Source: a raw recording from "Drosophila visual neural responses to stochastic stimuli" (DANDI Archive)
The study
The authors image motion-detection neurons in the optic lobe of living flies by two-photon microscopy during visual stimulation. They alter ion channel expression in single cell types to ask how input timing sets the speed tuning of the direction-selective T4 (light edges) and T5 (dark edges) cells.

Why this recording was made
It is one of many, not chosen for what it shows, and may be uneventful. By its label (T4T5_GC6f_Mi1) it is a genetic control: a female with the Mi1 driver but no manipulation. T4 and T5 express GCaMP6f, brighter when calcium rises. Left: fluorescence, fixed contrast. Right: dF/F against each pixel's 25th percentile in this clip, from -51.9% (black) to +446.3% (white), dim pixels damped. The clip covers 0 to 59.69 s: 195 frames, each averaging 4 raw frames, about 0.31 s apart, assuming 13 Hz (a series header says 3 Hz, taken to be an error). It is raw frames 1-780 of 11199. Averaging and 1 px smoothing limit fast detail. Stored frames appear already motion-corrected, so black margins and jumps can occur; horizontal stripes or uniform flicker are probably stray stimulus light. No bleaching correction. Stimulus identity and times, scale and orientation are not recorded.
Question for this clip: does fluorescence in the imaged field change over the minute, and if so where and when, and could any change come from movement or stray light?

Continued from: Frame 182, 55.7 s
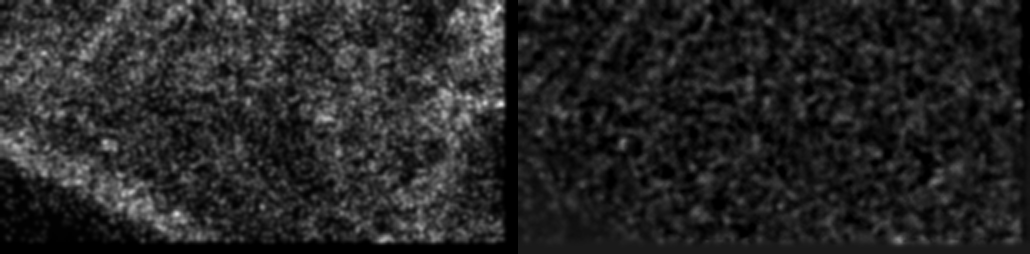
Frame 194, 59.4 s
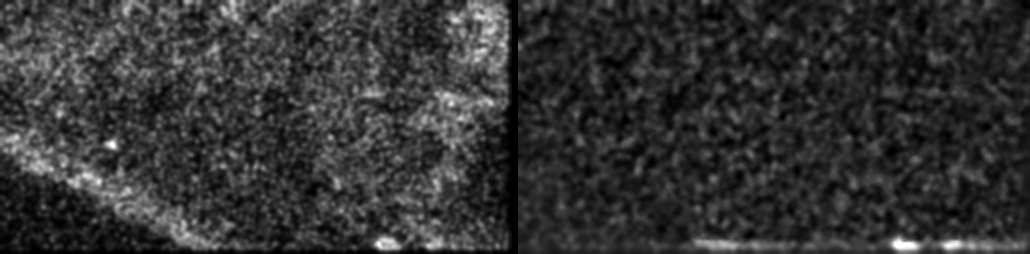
The T4/T5 population stays near resting calcium as stray light starts a third rise, and the one strong dF/F change is again tissue exposed by brain movement. From about 57 s the unlabelled region brightens, nearly doubling by 59.4 s, with no neurites rising beyond that background so far. As the empty lower margin closes from 56.0 to 56.6 s, the bright structure there returns, and dF/F rises along the same edge at the oblique band's lower end and, by 59.4 s, at a second site beside the structure. Repeated exposure and trimming with the margin fits displacement better than calcium entry, although a calcium change within the structure cannot be excluded.

A slanting fibre, probably a T4/T5 neurite, is sharp at 57.5 s and lost by 59.4 s, while the compact spot sharpens in place without a clear dF/F rise, as residual depth drift would produce. A punctum below the flank patch at 56.3 s is gone by 56.9 s, too brief to establish calcium entry. The clearest neural event remains the wave of 23.7–26.8 s, preceded by probable responses in the fibres, band and deep patch within the first 13 s.

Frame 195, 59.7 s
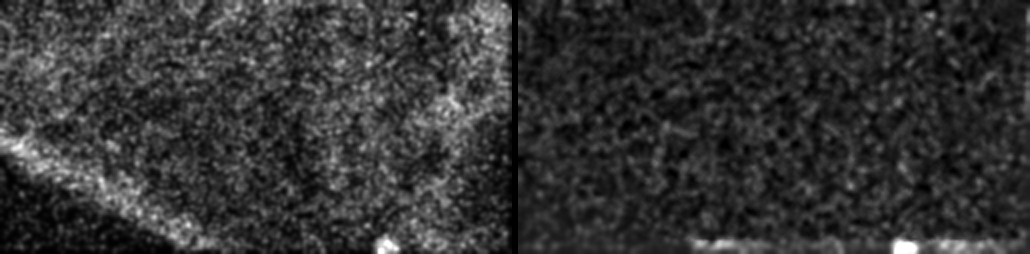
The T4/T5 population shows no calcium response in this last 0.3 s, and the brain is still moving slightly. The compact spot, sharp at 59.4 s, is lost by 59.7 s while the oblique band beside it becomes fuller, so a varicosity has probably slipped out of focus. The structure at the lower margin looks taller, and dF/F beside it spreads into a strip along the edge, as expected if more tissue is being exposed. Near the flank, the neurites form a different bright pattern without a matching dF/F rise, so slight displacement and photon noise explain it better than calcium entry.

Stray light, still part-way up its third rise, hardly changes between these two frames and would not remove one spot while strengthening other structures. The clip therefore ends before the tissue shows whether this light increase will drive it. The wave of 23.7–26.8 s moved across the neurites as the light fell, which favours a visual response; its direction tuning cannot be judged without the stimulus record.

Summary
T4 and T5 cells compare differently timed visual inputs and, from other work, let calcium in when light or dark edges move in their preferred direction (PMC7069908); GCaMP6f reports that rise. Here two kinds of change overlap. Stray light lifts the whole field, unlabelled region included, from about 9 to 14 s, falls from 20 to 26 s, repeats at 32–38 and 43–49 s, and rises again from 57 s. On top of this, local T4/T5 structures respond. Slanting fibres and the oblique band, probably T4 axons and dendrites, about double within 0.3–4 s and rise again at 9–11 s with a deep patch. At 23.7–26.8 s, as light falls, activity sweeps away from the lower margin in two fronts and peaks beside the flank patch at 24.9 s at nearly four times rest. Later light changes evoke no detectable response. From 35 s, the main dF/F changes follow the lower margin as brain movement exposes and hides tissue.

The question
Largely answered. Fluorescence changes both everywhere and locally. The field-wide swings are stray light, because unlabelled and labelled areas gain about the same absolute amount. The wave at 23.7–26.8 s is the best calcium response: it travels, peaks and decays in place, while nearby landmarks do not move with it. Fibre, band and deep-patch signals before 13 s are probably calcium too, since other control flies' bands and similar fibres brighten with rising light, but depth shifts cannot be excluded. Movement explains the lower-margin dF/F at 0.0 s and from 35 s, strongest near 48 and 59.7 s, and probably the compact spot's losses at 23.1, 44.9 and 59.7 s. Without stimulus times, a visual cause is inferred and direction tuning is unknown.

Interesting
1. Activity sweeps across the neurites as stray light falls. This fits T5 cells recruited in retinotopic order by a dark edge; another control fly responds in the same second. Confidence that it is calcium: high; that it is visual: moderate. Test: align all raw frames to the stimulus log and compare edge position with the active site.

2. The oblique band brightens at 2.8 and 10.5 s but not during the light fall at 24.9 s. In two other control flies it responds only to light increases, so it may be T4 dendrites in medulla layer 10. The 2.8 s rise has no matching stray-light change. Confidence in T4: moderate. Test: express GCaMP6f in T4 alone, with a red marker to track depth.

3. The second light rise and fall (32–38 and 43–49 s) evoke nothing detectable, although another control fly responds to both. The cells may have adapted or the responsive neurites drifted out of focus. Confidence in either: low. Test: repeat the cycle with volumetric imaging and depth correction.

